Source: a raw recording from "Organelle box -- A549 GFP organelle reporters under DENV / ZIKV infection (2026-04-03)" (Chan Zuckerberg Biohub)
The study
Live A549 human lung adenocarcinoma cells, each well carrying one GFP-tagged organelle marker, were imaged in 3D every 6 h on a spinning-disk confocal: uninfected (two wells), dengue-infected or Zika-infected.

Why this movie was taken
It is one field from uninfected control well B6, one of 17 control fields with this marker (wells A6 and B6), for comparison with dengue (C6) and Zika (D6) fields. It was not chosen for what it shows and may be uneventful. Left: GFP-tagged MAP1LC3B, a marker for autophagosomes, as a maximum projection that may not span the cells' whole depth; gamma 0.7, and the brightest parts can saturate. Right: label-free phase of the same field, one plane. Both are grey; no channel marks nuclei, membranes or infection. Scale 0.352 µm per pixel. Only 4 frames, at 0, 6, 12 and 18 h after the first, so cells can move, divide or detach unseen between frames. Contrast is fixed across the set; bleaching, drift and focus are uncorrected. Fields of one well may overlap.

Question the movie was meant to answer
How do MAP1LC3B signal, its distribution, and cell shape and number behave over 18 h without virus, as a baseline for the infected wells?

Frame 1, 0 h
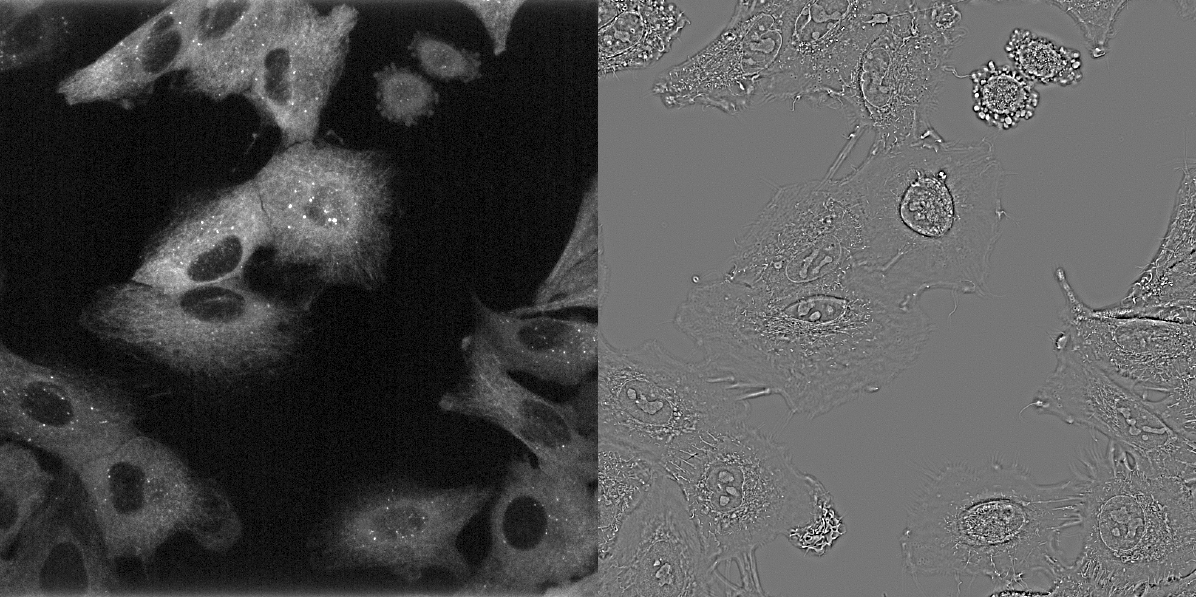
These A549 lung carcinoma cells are running what looks like low-level, basal autophagy. In autophagy, cytosolic LC3B is conjugated to phosphatidylethanolamine on growing autophagosome membranes, which then fuse with lysosomes. The diffuse GFP signal is therefore mostly unconjugated LC3B, while bright puncta are candidate autophagosomes or autolysosomes. Because puncta number reflects formation minus clearance, a snapshot cannot measure flux. Dengue and Zika are known to engage this pathway, so the experiment needs to know how far LC3B and cell shape drift without virus.

Most cells here are flat, well spread and subconfluent, covering a little over half of the field and touching neighbours in small groups. LC3B fills their cytoplasm and is weaker in the nuclei, with only scattered small puncta. Its faintly fibrous texture may reflect LC3B's known association with microtubules, though no marker tests this. Expression differs between cells, so total brightness alone is a poor autophagy readout.

Two spread cells, the right-hand cell of the central trio and one at the edge of the lower group, share a different state. Puncta cluster around the nuclear region, phase shows a sharply outlined, dense body there, and LC3B hardly spares it, at about 0.8 of the surrounding cytoplasm against about 0.3 in ordinary neighbours. Cytoplasm heaped over the nucleus, early stress or preparation for division could explain this. Nearby, two adjacent cells are rounded and covered in blebs, with no LC3B-poor nucleus in either; they could be dying or be daughters finishing division, and later frames may help decide.

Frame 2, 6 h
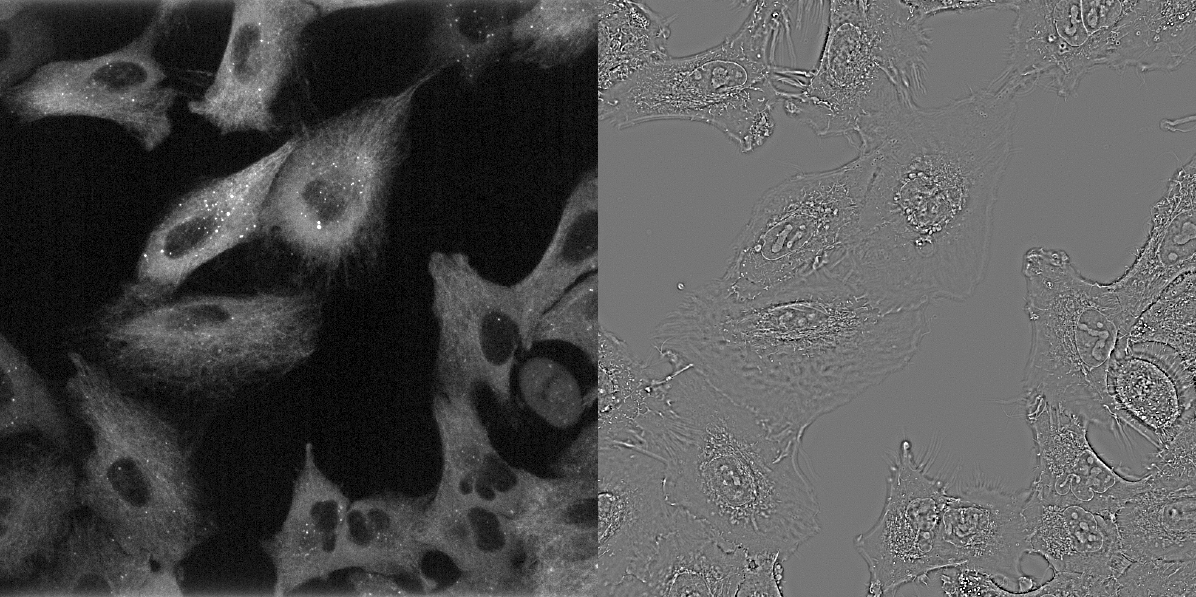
The population is dividing without virus, while cells remodel their shape and autophagic compartments. At the right, a cell has rounded up with retraction fibres around it in phase, and an LC3B-poor bar crosses its middle, perpendicular to its long axis: a metaphase plate. LC3B is slightly higher on both sides of the bar, where the spindle should be, though in this dim cell the difference is small. The dark gap around it is the space left by retraction from its neighbours.

In the central trio, the left cell has narrowed and gained larger, more numerous LC3B puncta beside its nucleus, about 65 against about 40 at 0 h. This suggests more autophagosome formation or slower clearance, although gathering of the cytoplasm could also make puncta easier to see. Its right-hand neighbour remains spread and extends a tapered process. It keeps only a few large puncta, its nuclear outline has softened in phase and its nucleus is again LC3B-poor, so it was probably not dying. LC3B filaments run along that process, strengthening the microtubule reading.

The blebbed pair is gone from its place. Spread cells now lie nearby, but respreading daughters cannot be told from detachment plus immigration. Below, two small adjoining cells lie where the other cell with a dense nuclear region was at 0 h. They could be its daughters, in which case that state came before division, but immigration is possible.

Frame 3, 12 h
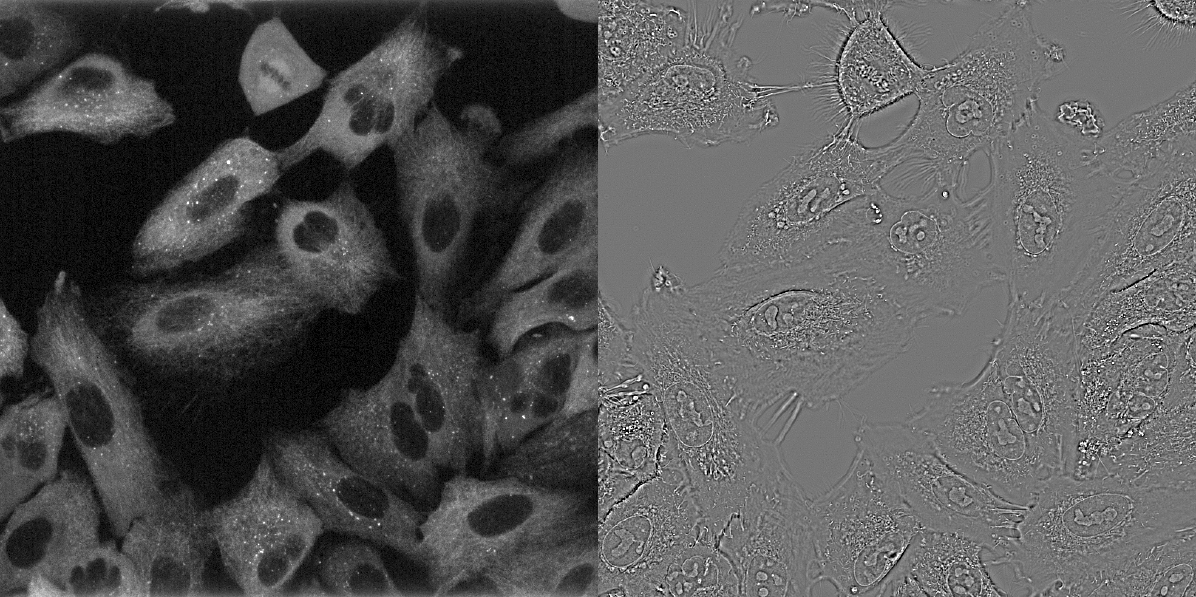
The population keeps proliferating without virus. At the top, a cell has rounded up, leaving retraction fibres anchored to the substrate in phase. A ragged LC3B-poor bar crosses it, flanked by zones about 30% brighter than the rest of its cytoplasm: a metaphase plate, with LC3B enriched where the spindle should be. This repeats the fainter pattern of the 6 h metaphase cell and fits LC3B's microtubule association better than general cytoplasmic filling. The cell holds very few puncta, as in other cell lines, where LC3 puncta fall in mitosis although flux continues [PMC5129964]. It is probably the spread cell seen there at 6 h. A second rounded cell fringed by retraction fibres enters at the upper corner, probably also in mitosis, but is cut off by the field edge.

The 6 h metaphase cell is gone. In its place lies a similarly dim patch with two apposed, lobed nuclei, either daughters still pressed together or one binucleate cell. The large right-hand cell of the trio is also gone, and two cells with lobed nuclei and only small puncta lie there. They may be its daughters, though one could be the original cell contracted, or an immigrant.

More cells now occupy the former gaps, through division, migration or both. The left trio cell keeps its puncta, but they are fewer and less clustered, so its autophagic load has not kept rising. A small granular lobe with faint LC3B at a spread cell's margin looks like a ruffling edge rather than a dead cell.

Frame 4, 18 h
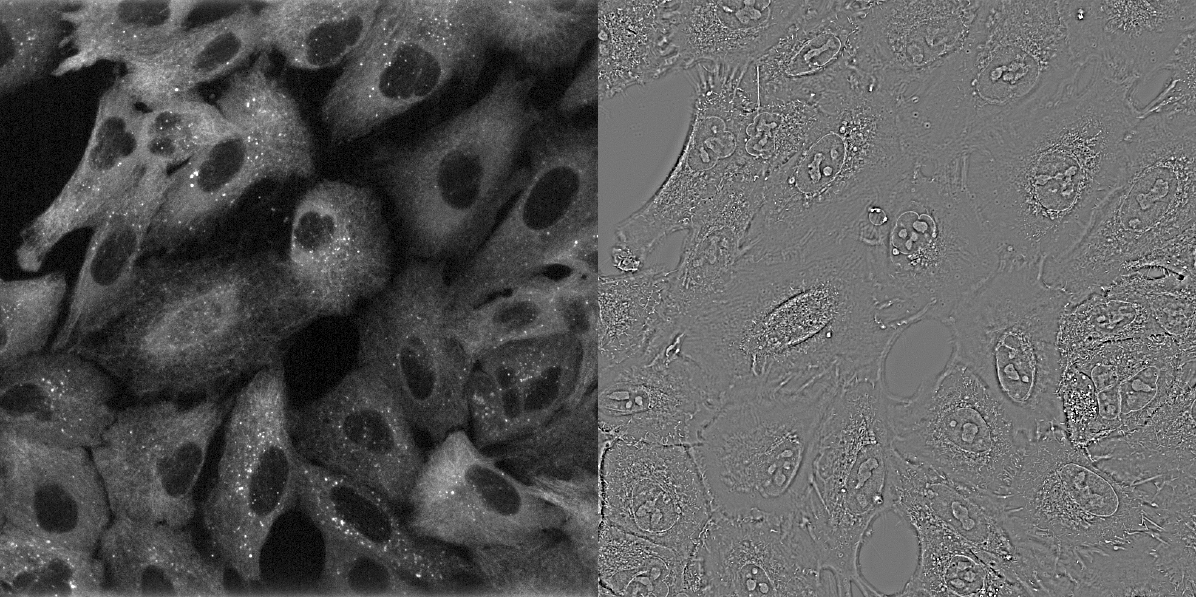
The uninfected cells have nearly closed the monolayer, covering about 90% of the field and leaving a gap at the left and a few smooth-edged holes. Division probably contributed, but so did spreading and migration. The metaphase cell is gone and spread cells occupy its area, so it probably finished dividing, though its daughters cannot be identified.

Several cells now hold more or brighter LC3B puncta, some clustered beside nuclei, while neighbours have few. Bright puncta per cell area are roughly 1.7 to 2 times the 12 h level, after staying level or falling slightly until then. Part of this is a change within individual cells: the small central cell, recognisable by its lobed nucleus, has gone from about 14 puncta to about 33. Incoming puncta-rich cells may supply the rest. Faster autophagosome formation or slower clearance would both fit, and crowding or nutrient depletion are only possible causes. This uneven, virus-independent rise needs allowing for in the infected wells.

The broad central cell remains spread, but LC3B no longer spares its nuclear region, where phase shows a narrow, dense body without clear nucleoli. Sparing had been weakening since 0 h, from about a third of the surrounding level to about half at 12 h, and is now lost. LC3B may have entered the nucleus, or cytoplasm may overlie it; stress or early mitosis is possible.

The small central cell's nucleus keeps its lobes after six hours, so in these cells lobing can outlast the first hours after any division.

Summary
Autophagy recycles cytoplasm: LC3B is lipidated onto growing autophagosomes, which fuse with lysosomes. Here most LC3B stayed diffuse in the cytoplasm and usually spared nuclei, with a minority in puncta, consistent with basal autophagy. At 0 h, subconfluent A549 cells carried scattered puncta, two spread cells had dense, poorly spared nuclear regions, and two blebbed cells were dying or finishing division. By 6 h the blebbed pair had left its place, one cell of the central trio had narrowed and gained perinuclear puncta, and a rounded cell at the right was in metaphase. At 12 h a second cell was in metaphase, with LC3B excluded from its chromosome plate and enriched beside it, and another rounded cell lay at the field edge, so the population was dividing throughout. The narrowed cell's puncta had become fewer and less clustered, so its load varied rather than rising steadily. By 18 h, division, spreading and probably immigration had nearly closed the monolayer, and several cells held more or brighter puncta while their neighbours held few. Six-hour gaps hide most individual fates, and puncta cannot reveal flux.

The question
The movie answers this partly. Without virus, LC3B remained mainly diffuse and faintly fibrous at every time point, and its typical brightness within cells hardly changed. Puncta per cell area were level or slightly falling to 12 h, then rose roughly 1.7 to 2 times by 18 h, unevenly between cells. Cells went from small groups covering a little under 60% of the field to a sheet covering about 90%, and visible nuclei rose from roughly 18 to roughly 30; one cell was in metaphase at 6 h and another at 12 h. Widespread death was not evident, although detached cells could be missed. The late rise in puncta is not a fixed control response: another uninfected field, from well A6, closed to the same extent with no net rise over 18 h. Crowding alone therefore does not explain it, and infected wells need several control fields matched for time and density. One field of 17, with uneven expression and uncorrected bleaching and focus, cannot give the control range or autophagic flux.

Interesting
1. LC3B flanks the metaphase plate, where the spindle should be, about 30% above the rest of the cytoplasm at 12 h and more faintly in the dim 6 h cell. It may bind spindle microtubules. I am fairly confident of the 12 h pattern, less of the 6 h pattern and of the binding. Test with a tubulin co-label, brief nocodazole treatment, GFP alone and lipidation-deficient LC3B.

2. Nuclear sparing of LC3B is weak in two cells at 0 h and lost in the broad central cell by 18 h, all with a sharply outlined, dense nuclear region in phase. The right trio cell regained sparing and remained spread at 6 h, so this state may be reversible rather than early death; two small cells lay in the other's place at 6 h, so it may instead precede division. Confidence is low, because overlying cytoplasm could mimic it. Test with a nuclear marker, single optical sections and 10-minute imaging.

3. Several cells have deeply lobed nuclei, and the small central cell keeps this shape from 12 to 18 h. Two apposed, lobed nuclei also lie where the 6 h metaphase cell was. Faulty mitosis, failed cytokinesis or a stable lamina abnormality could explain it. Persistence is moderately certain, cause unknown. Test with DNA and lamin labels, lineage tracking and untransfected A549 cells.

